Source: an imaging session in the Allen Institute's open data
# When a mouse falls still, inhibitory activity in visual cortex shifts toward the surface and echoes each flash at 4 Hz

Halfway through an hour of training, a mouse all but stopped working. It had been fidgeting on its wheel and licking for water when a picture changed. Now it sat motionless for long stretches while the pictures went on flashing.

Most inhibitory neurons in its visual cortex quietened. But a minority, most of them in the top tenth of a millimetre, did the opposite and grew more active for up to half a minute after each last movement. The population also began to pulse together in short bursts, three beats to a flash. Through all this, the cells kept signalling the picture changes that the mouse no longer reported.

## The circuit and the experiment

Inhibitory neurons control when, and on which part of the cell, cortical pyramidal neurons can be excited. Other work has established a rough division of labour. Parvalbumin cells inhibit cell bodies, somatostatin cells inhibit dendrites, and VIP cells mainly inhibit other inhibitory cells. Layer 1, roughly the top 100 µm, holds the tips of pyramidal dendrites and has its own inhibitory residents, including the slow-acting neurogliaform cells.

In this four-month-old male, inhibitory neurons of all classes carried the calcium indicator jGCaMP8s. Eight planes of primary visual cortex, 40 to 305 µm deep, were each imaged about 9.5 times a second. They yielded 469 cells, not counting possible duplicates between planes or cells near the drifting edge of the field. The cells' classes are unknown. Activity is given as the percentage rise of fluorescence above baseline (ΔF/F).

The mouse was at the training stage that introduces natural images. One of eight pictures flashed for 250 ms every 750 ms, repeated at least nine times, and then changed. A prompt lick earned water. The mouse caught 60 of 148 changes in the first 32 minutes and only 9 of 152 afterwards. It licked at just 1 of 42 sham changes, although premature licks cut short 97 trials.

It ran for only about a minute. The useful contrast is therefore between **fidgeting**, 30 minutes of rocking the wheel at about 0.7 cm/s, and **stillness**, 13 minutes with the wheel essentially at rest, nearly all in the second half. No pupil measurement was available, so reading stillness as low arousal is an inference.

## 1. A superficial minority works hardest when the mouse is still

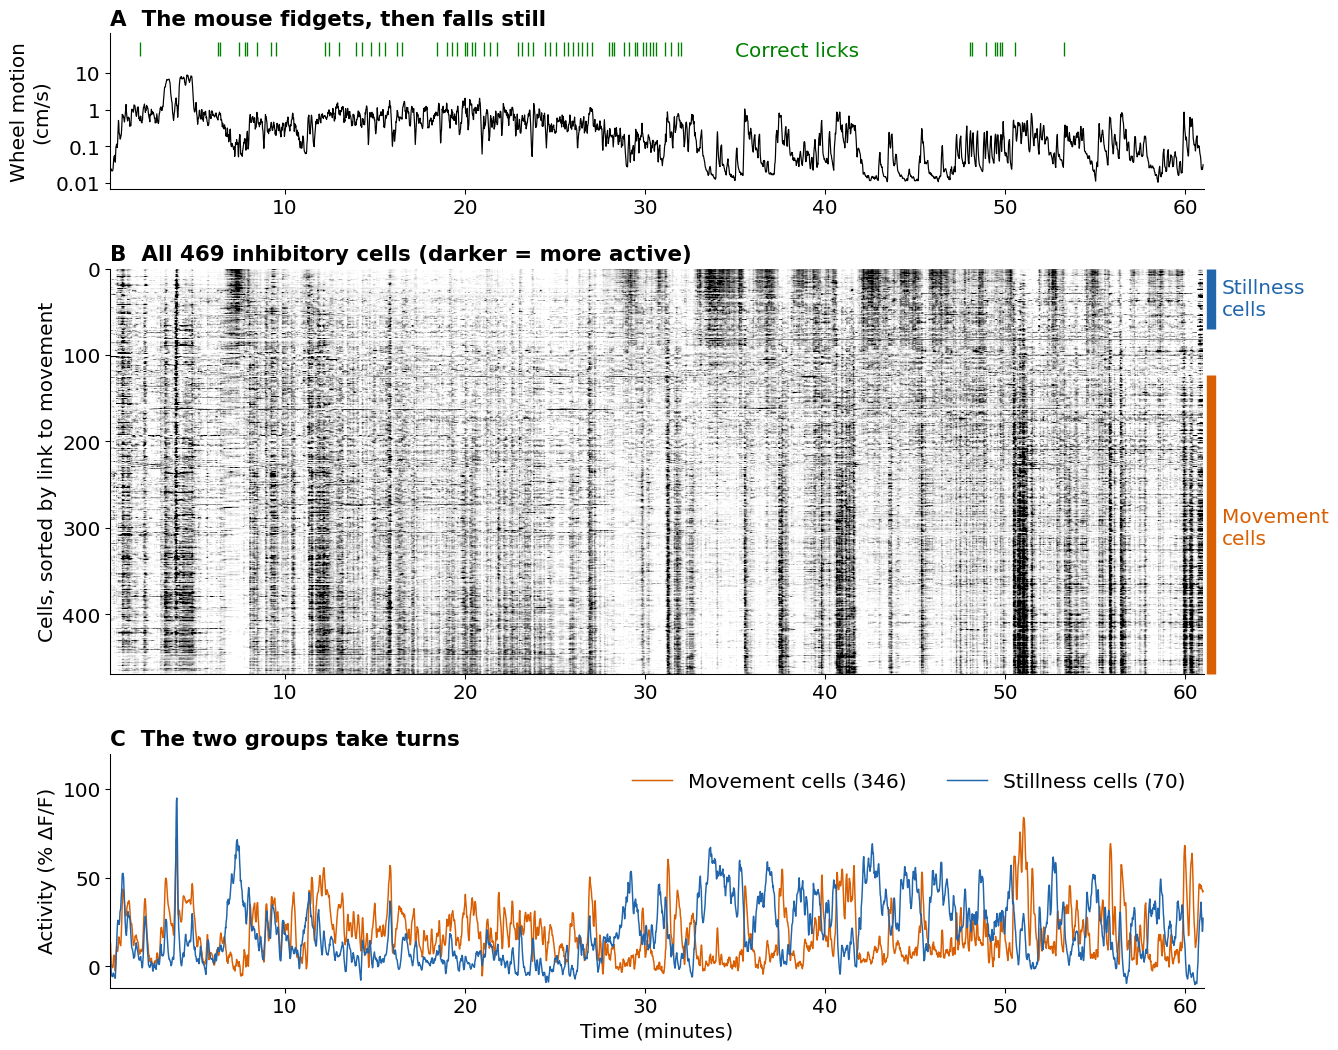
Of the 469 cells, 346 (74%) rose and fell with wheel motion. The median activity of these "movement cells" was 18% during fidgeting and 5% in stillness. Another 70 (15%) did the reverse. These "stillness cells" went from 7% during fidgeting to 29% in stillness.

Small movements mattered more than the pictures. From second to second, wheel motion predicted 17% of a typical cell's variance in held-out data, and the images predicted 6%. Nor did the population need running to become highly active. It surged 21 times, for about 11 seconds each, and only two of those surges peaked during a run.

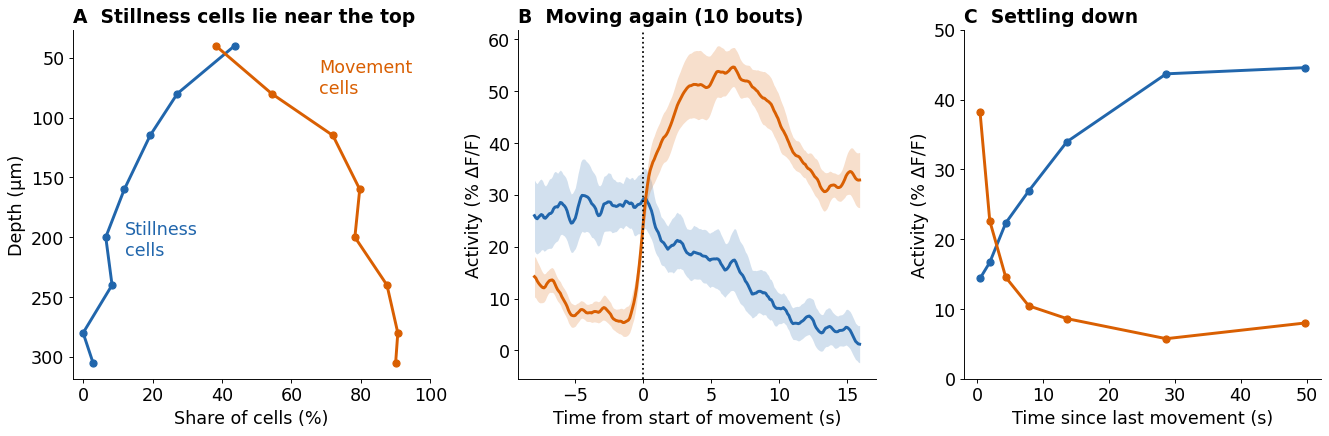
The two groups were graded by depth. Stillness cells made up 44% of the cells at 40 µm, 27% at 80 µm and 19% at 115 µm, but only 2 of the 134 cells at 280 and 305 µm. Movement cells climbed from 38% at the top to 90% at the bottom. Only the topmost plane was split about evenly, and the shift toward the surface was relative. Within the second half, mean activity in layer 1 fell from 30% during fidgeting to 20% in stillness, while the two deepest planes fell from 37% to 7%.

The preference was stable: the cells' links to movement in the two halves of the session correlated at 0.91. The focus drifted during the hour, by about 14 µm in the top plane and 3–4 µm in the deepest two. That is an unlikely cause, because stillness cells rose and fell with each pause, and the gradient held within the last 20 minutes alone.

The neuropil, the mesh of labelled fibres around each cell, accounts for part of the count. It dimmed in stillness, so correcting for it flatters stillness cells. Without any correction, 39 of the 70 still qualified, and 34 of those lay in the top three planes. The gradient is firmer than the exact percentages.

Other work suggests who these cells might be. Bugeon and colleagues (2022, Nature) identified imaged visual cortex cells by their genes. Some putative neurogliaform subtypes and a putative layer 1 VIP type were most active in quiet, synchronized states, while other layer 1 types preferred running. That fits the split seen here.

One thing fits less well. In that study, parvalbumin basket cells also preferred quiet, yet the deep planes here, which should contain many, had almost no stillness cells. The flashing pictures may explain this, since running raises the activity of parvalbumin, somatostatin and VIP cells alike during visual stimulation (Pakan and colleagues, 2016, eLife).

## 2. The handover is slow, and it is not a simple seesaw

In ten sustained bouts of movement that followed a long pause, movement cells jumped from 7% to 35% in about a second. Stillness cells took seven or eight seconds to lose half their activity and twelve to approach baseline. Brief twitches trimmed it by only about a fifth.

The return was slower still. Movement cells shed most of their activity within six seconds of the last movement. Stillness cells climbed from 14% in the first second to 27% after 6–10 seconds, and levelled off near 44% after 20–40 seconds. They behaved like a gauge of the time since the last sustained movement, although accumulating calcium may stretch these times.

They did not simply mark quitting or a full stomach. Around minute seven, the mouse spent 70 seconds nearly motionless between licks. It licked about every six seconds, mostly too early, and caught all three changes it was offered. Stillness cells averaged 47% during that spell, against 10% before and after.

Two observations show that "stillness cell" is only a shorthand. In the 20 seconds before the flashes began, the mouse was motionless and these cells sat at baseline. Immobility alone was not enough; they may need visual drive, or a relaxed animal. And their largest burst of the hour, reaching 110%, came at minute four, when the mouse pushed the wheel backwards between two runs and both groups rose together. The groups took turns in the second half (correlation −0.45) but not across the first (0.06).

A known connection could produce this. In auditory cortex, somatostatin cells strongly inhibit layer 1 cells that carry the marker NDNF, and can override their sensory responses (Abs and colleagues, 2018, Neuron). My guess is that movement recruits deeper somatostatin cells, which hold part of layer 1 down, and that rest releases it. A startling event might excite layer 1 strongly enough to break through. The slow time course also suggests a fading neuromodulator such as acetylcholine. This session tests neither idea.

## 3. In stillness, the population beats three times per flash

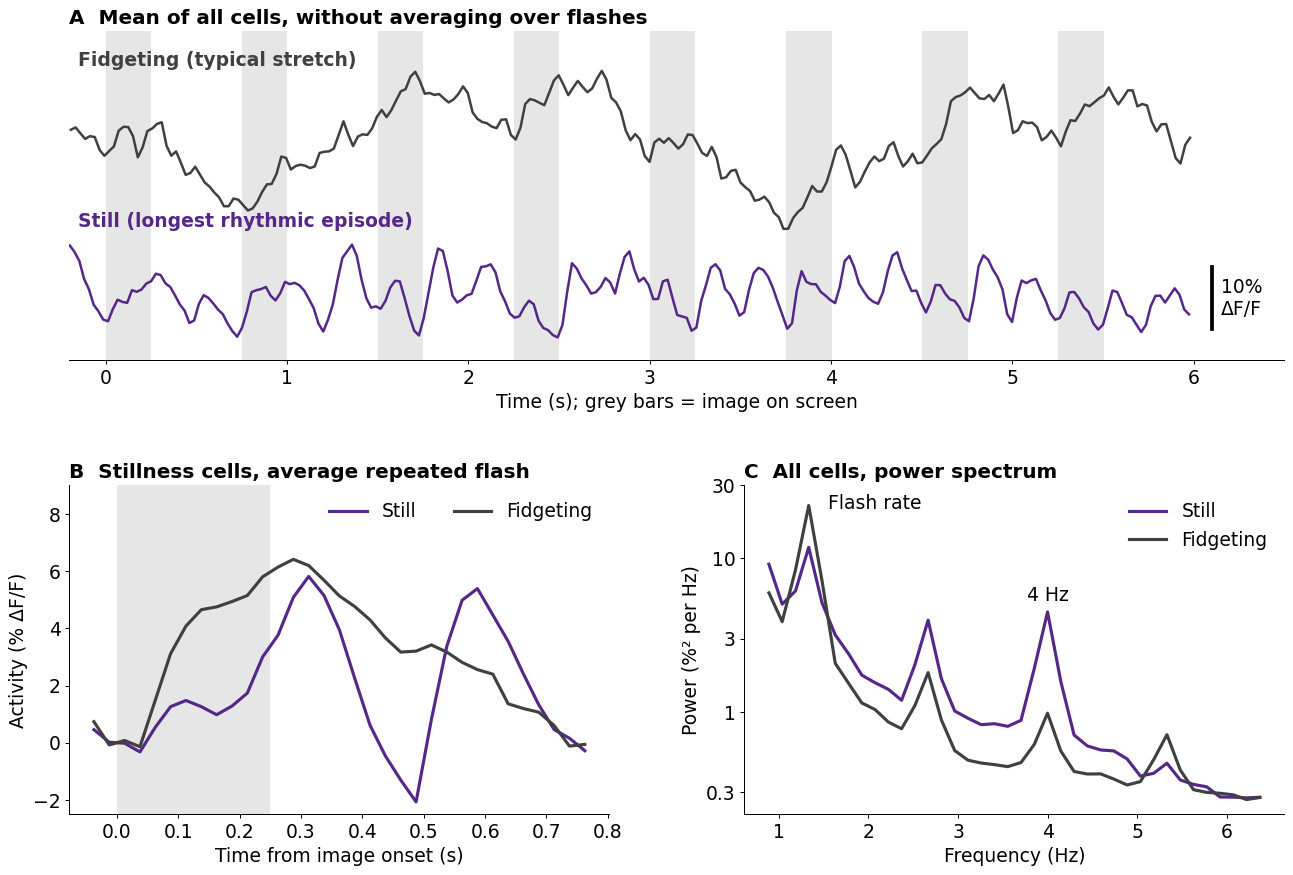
During fidgeting, each flash raised one broad hump of activity. In stillness the hump broke into three peaks, at about 0.1, 0.3 and 0.6 seconds. The early response shrank, from 4.0% to 1.7% across all cells. The third peak arrived on a blank screen, more than 300 ms after the picture had gone. In stillness cells it was almost as tall as the main response.

Repeated flash after flash, the peaks formed a 4 Hz rhythm visible without averaging over trials. Because the planes were scanned in four staggered pairs, the population as a whole was sampled 38 times a second, fast enough to resolve it. Power at 4 Hz was 4.6 times greater in stillness than in fidgeting, and 3.3 times greater than in fidgeting from the same half of the session.

The rhythm came in bursts. Strong episodes, at a level reached in only 1% of fidgeting time, filled 18% of still time. Most lasted under a second, the longest almost five. During these episodes 91% of cells followed the beat, nearly all within about 40 ms of the common phase. The neuropil beat too, and with it subtracted in full, a stricter test, 55% of cells still followed. Stillness cells swung 1.8 times as far as movement cells.

Brain motion is a poor explanation, since the wheel was at rest and cells at every depth brightened together. The picture mattered too: strong episodes accompanied 2% of still-state flashes for one image and 34% for another.

Mouse visual cortex is known to produce 3–5 Hz oscillations that reduce visual responses (Einstein and colleagues, 2017, Journal of Neuroscience) and involve the loop with the thalamus (Nestvogel and McCormick, 2022, Neuron). Familiar stimuli evoke a similar rhythm (Gao and colleagues, 2021, Journal of Neuroscience). This may be the same phenomenon seen through inhibitory cells, although Einstein and colleagues found it about equally often at high and low arousal.

The task may be unusually good at driving it. A 250 ms flash is exactly one 4 Hz cycle, and the flash period is exactly three, so every onset and offset could push the circuit in time. The beat was indeed locked to the flashes, with a phase consistency of 0.64 on a scale where random timing gave 0.03.

That same coincidence leaves a rival reading: an onset response, an offset response and one rebound, with no sustained oscillator. Activity left over beyond the average flash response had 1.7 times more 3–5 Hz power in stillness, but slower fluctuations grew almost as much. The better hint of a real resonance came from the neuropil, where that band grew 3.6-fold, twice as much as the band below it. The rhythm tracked the stillness cells' slow rise within still periods (correlation 0.52), but was weak during the quiet spell at minute seven.

## 4. A changed picture recruits inhibition whether or not the mouse responds

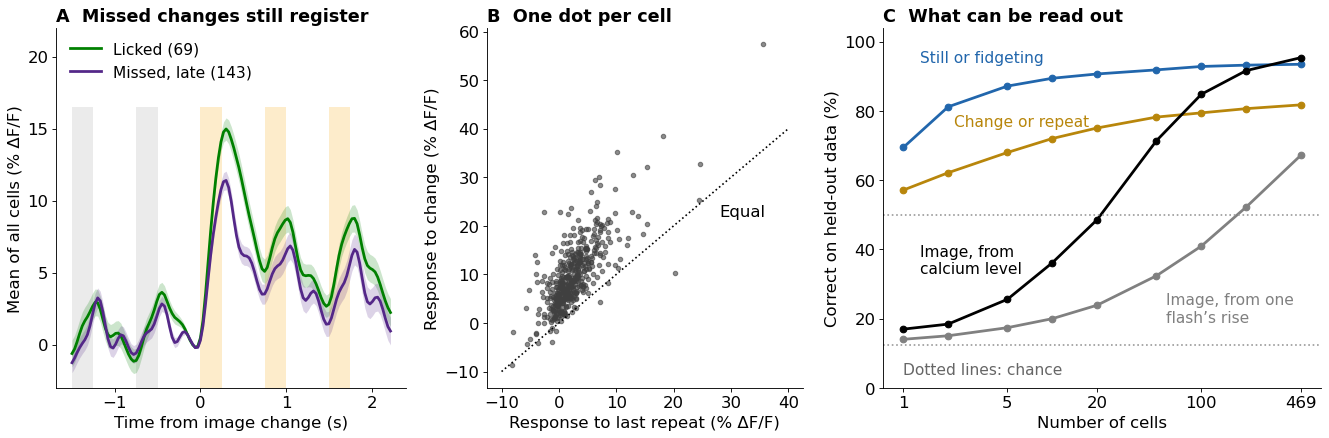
A new picture raised mean activity by 9.8%, four times the 2.5% raised by the preceding repeat. The rise began about 50 ms after onset and peaked near 300 ms, well before the typical lick at 530 ms. Sham changes gave only the ordinary 2.5%.

The effect was strikingly one-sided. In all, 380 cells (81%) responded more to a change than to a repeat, and just one responded less. With the neuropil subtracted in full, the counts were 261 and 4. Stillness cells joined in, 58 of the 70 preferring changes.

State altered the response to repeats but spared the extra response to change. The last repeat evoked 3.3% during fidgeting and 1.2% in stillness. A change added 6.9 ± 0.6 percentage points in the first case and 7.2 ± 0.8 in the second (± standard error). It added 6.9 points even on 76 changes with no lick, no reward and virtually no wheel movement.

The likely mechanism is adaptation. Repetition weakens the pathways that carry one picture, a different picture arrives through rested ones, and inhibitory cells pool the resulting excitation. A dedicated surprise signal is not needed to explain this, though the session cannot exclude one.

## 5. The cells say little about whether the mouse will lick

Changes that drew a lick did evoke more activity than those missed late in the session, 11.7% against 8.8%. A readout trained to tell changes from repeats flagged 86% of the former and 69% of the latter, with about 11% false alarms. The signal was somewhat weaker after the mouse gave up, but it remained present on most of the changes the mouse let pass.

Within the working period, 59 hits and 62 misses differed by 1.9 points. That gap fell to 0.8 ± 0.8 once the picture and the time in the session were allowed for. Prediction of the choice from all cells likewise fell from 66% to 51%, which is chance, and no single cell then reliably distinguished the two outcomes.

A small choice signal could hide in so few trials. Still, the collapse from 41% to 6% of changes caught was far larger than any loss of visual signal here. It probably arose in circuits that govern motivation and action. Consistent with that, the mouse did not even lick after 6 of its last 13 free rewards.

## 6. Five cells reveal the animal's state, but the picture takes dozens to hundreds

On held-out stretches of the second half, one randomly chosen cell told stillness from fidgeting about 70% of the time. Five cells reached 87%, and all 469 reached 94%. Telling a change from a repeat reached 75% with 20 cells and crept up only to 82% with all of them. Both signals are widely shared, so extra cells mostly repeat what the first few say.

Picture identity kept gaining from more cells. From the rise caused by a single flash, 20 cells named the picture 24% of the time, 100 cells 41% and all cells 67%, against a chance level of 12.5%. The first flash of a new picture was the most legible, at 90%. The standing calcium level, which also carries the trace of earlier repeats, did better overall: 71% from 50 cells and 95% from all.

The picture stayed legible through the rhythm. The readout from the rise did fall, from 72% during fidgeting to 61% in stillness and 46% during strong 4 Hz episodes, probably because the beat disturbs the baseline before each flash. But the readout from calcium level held at 96%, 95% and 93%. Firing estimated from the calcium signal during a single flash likewise gave 90%, 84% and 86%.

## 7. Inhibition is dense, and almost no cell ignores the screen

Repeated flashes excited 73% of cells and suppressed 10%. That balance depends on the neuropil, and becomes 45% and 26% when it is subtracted in full. The median response grew with depth, from 1.1% at 40 µm to 3.9% at 305 µm, perhaps because deeper cells lie closer to the main thalamic input.

Tuning was broad. A typical excited cell answered five of the eight pictures, with a sparseness of 0.31 on a scale from 0 (all pictures alike) to 1 (one picture only). Although 80% of cells distinguished between pictures, 77% of those favoured one of the same three. This is what would be expected if each cell pooled many excitatory neighbours and inherited their common biases.

Only 15 cells (3%) showed no response to flashes, picture identity or changes, or 35 (7%) under the stricter neuropil test. Ten of those 15 still followed the animal's movement state.

## What this suggests

These measurements come from one patch of cortex in one mouse on one day. They cannot show what training changed, and no excitatory cells were recorded. They do show three things superimposed in the same inhibitory cells: a slow balance between superficial and deeper groups, a fast flash-locked rhythm that strengthens at rest, and a response to change that survives both.

If the stillness cells are largely neurogliaform, then rest hands control of the pyramidal dendrite tips to a slow form of inhibition, just where feedback from other areas arrives. The cortex could then go on registering pictures while listening less to the rest of the brain. That is a guess. Identifying these cells by their genes, and changing the flash timing to see whether the 4 Hz beat keeps its own pace, would be the first tests of this picture.

